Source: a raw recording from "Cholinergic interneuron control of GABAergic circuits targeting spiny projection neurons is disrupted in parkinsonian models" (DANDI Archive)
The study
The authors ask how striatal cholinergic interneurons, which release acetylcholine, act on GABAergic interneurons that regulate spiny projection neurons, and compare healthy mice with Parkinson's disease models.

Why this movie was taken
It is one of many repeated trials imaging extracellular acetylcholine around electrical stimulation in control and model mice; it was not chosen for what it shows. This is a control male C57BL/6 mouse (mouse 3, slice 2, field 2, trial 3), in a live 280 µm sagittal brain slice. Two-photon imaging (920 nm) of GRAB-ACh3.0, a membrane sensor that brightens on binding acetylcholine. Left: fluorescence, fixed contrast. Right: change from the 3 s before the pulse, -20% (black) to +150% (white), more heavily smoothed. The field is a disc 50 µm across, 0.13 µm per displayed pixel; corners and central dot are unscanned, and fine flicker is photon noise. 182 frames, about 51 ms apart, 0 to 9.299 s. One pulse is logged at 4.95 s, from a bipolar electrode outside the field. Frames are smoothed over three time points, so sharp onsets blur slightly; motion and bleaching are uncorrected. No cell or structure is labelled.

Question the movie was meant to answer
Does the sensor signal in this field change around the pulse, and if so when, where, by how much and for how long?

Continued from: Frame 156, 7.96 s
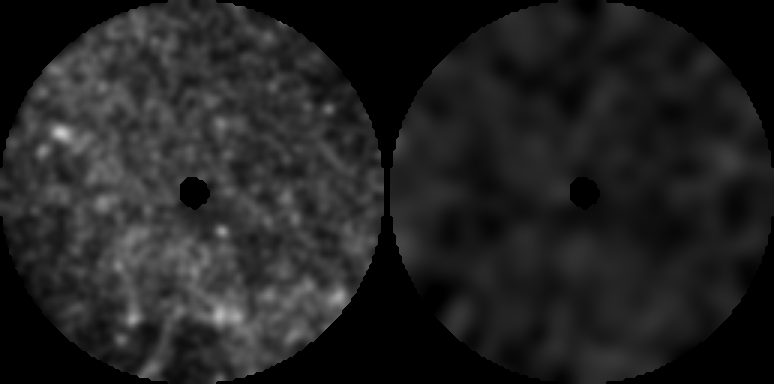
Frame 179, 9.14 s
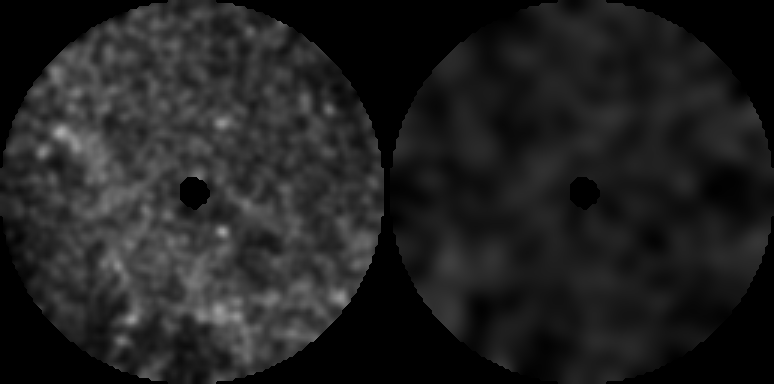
The neuropil holds its resting acetylcholine level to 9.14 s, over 4 s after the pulse, with no late release or distinct dip. GRAB-ACh signal averages about 1-3% below baseline, sinking slowly as bleaching would, and local lifts of about 20%, such as one toward the lower margin at 8.17 s, are gone by the next frame shown. The bright sensor-bearing spots keep their places, so the tissue has stayed stable.

In this trial, then, one pulse drew one large release across nearly the whole patch: a rise within about a frame, a smoothed peak near 80-90%, an initial decay near 0.2 s, and a weak tail of several percent that ended about 1.4 s after the pulse. Synchronous firing of cholinergic axons followed by cholinesterase clearance probably explains the main transient, with sensor unbinding stretching the fall. Without blockers, the movie cannot separate directly excited axons from recruited interneurons, nor show how GABAergic interneurons responded. A pause too small for this patch also remains possible.

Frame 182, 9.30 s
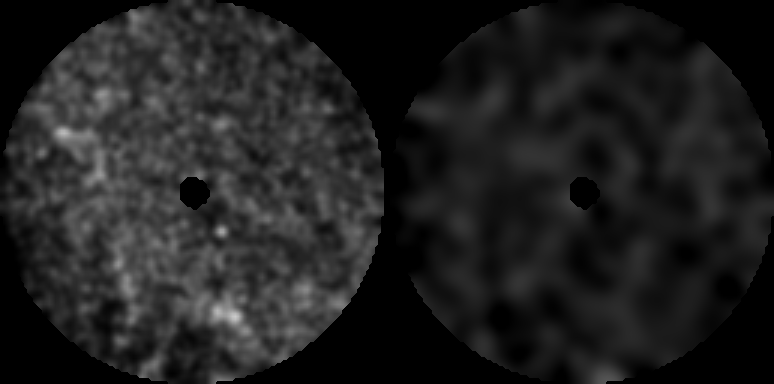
The neuropil ends the trial at its resting acetylcholine level, 4.35 s after the pulse, with no further release. GRAB-ACh signal averages about 3-4% below baseline, in line with the slow drift, and the mottling is only a little coarser at 9.30 s, where the last frame probably has fewer time points to average.

A small patch at the lower margin stands out only in the last frame, at about 35% above baseline. It lies at the very edge, where the ratio is unstable, and the recording stops before it could show a decay, so it is not evidence of a varicosity releasing. One side of the rim also darkens over these frames, to nearly 10% below baseline; with nothing similar in the interior, an edge or scan effect is likelier than local acetylcholine loss.

The brightest sensor-bearing spots stay in place. The overall answer therefore stands: one large, nearly patch-wide acetylcholine transient with a weak tail followed the pulse, with no later release detectable in this field.

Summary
Striatal cholinergic axons release acetylcholine from many varicosities, and cholinesterase removes it quickly, as known from other work. GRAB-ACh3.0 reports the extracellular transmitter with its own binding delay. Well before the pulse, the neuropil probably released a little acetylcholine spontaneously: the field rose to about 13% above baseline at 0.21-0.26 s, with a marginal patch at 55-65%, and smaller lifts returned to the same places near 0.8 and 1.5 s. From about 1.8 to 4.83 s the field held a resting level; its absolute value is unknown.

After the pulse at 4.95 s, acetylcholine rose across nearly the whole patch. Averaging made the rise appear at 4.88 s, and GRAB-ACh signal peaked at 4.98-5.03 s. Near-simultaneous release from many local varicosities probably explains this better than spread from the distant electrode. The signal first fell by about a fifth to a quarter per frame, near a 0.2 s time constant, then more slowly. A tail of 6-7% remained at 5.70-5.91 s and ended by about 6.4 s. No second large release, rebound or convincing pause followed through 9.30 s; the slow sinking of the average fits bleaching.

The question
Yes: the sensor signal changes clearly, and the movie answers the question well for this field and trial. The rise starts at the pulse within frame and averaging limits (4.88-4.98 s) and covers nearly the whole disc, with weak responses near the lower edge and in a few small spots. The smoothed peak is about 83% above baseline for the field, about 90% centrally and 85% at the rim. The rim lags by about a frame, as an inward scan would give. The signal halves by 5.14-5.19 s, is about 10% by 5.55 s, and is back to rest by about 6.4 s. True peak size, onset within a frame and free acetylcholine remain unresolved. One control trial cannot address Parkinsonian changes or GABAergic interneurons.

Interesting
1. Unprompted rises came before the pulse. The first covered about nine-tenths of the field, and two patches a few micrometres wide lifted repeatedly. Spontaneous firing of nearby cholinergic interneurons could produce this. I am confident that it is not photon noise, less so of the cause, since a start-of-scan effect is possible for the first rise. Longer unstimulated recordings, with sodium channel block or a muscarinic antagonist to silence the sensor, would test it.

2. The evoked fall slows with time, and its first phase (near 0.2 s) is slower than the fall of the small early rise (near 0.12 s). Unbinding of the sensor alone may therefore not set the evoked decay; lingering acetylcholine or scattered release may contribute. I am moderately sure of the times, unsure of the cause. The late tail was smaller in two comparison control trials. Elsewhere, cholinesterase inhibition lengthened such signals in striatal slices [PMC13449880]; doing so here, with calibrated brief acetylcholine applications, would separate clearance from unbinding.

3. Weak responses persist from 4.93 to about 5.29 s, most strongly in a region near the lower edge whose core reaches only about 20%. The smaller weak sites, including an oblique band, are as bright as or brighter than most tissue at rest, so missing sensor is not the reason. Fluorescence that cannot respond, such as sensor inside cells, or locally less acetylcholine is needed. I am fairly sure of the lower-edge region and the band, less so of the spots. Structural labelling and saturating acetylcholine would test this.

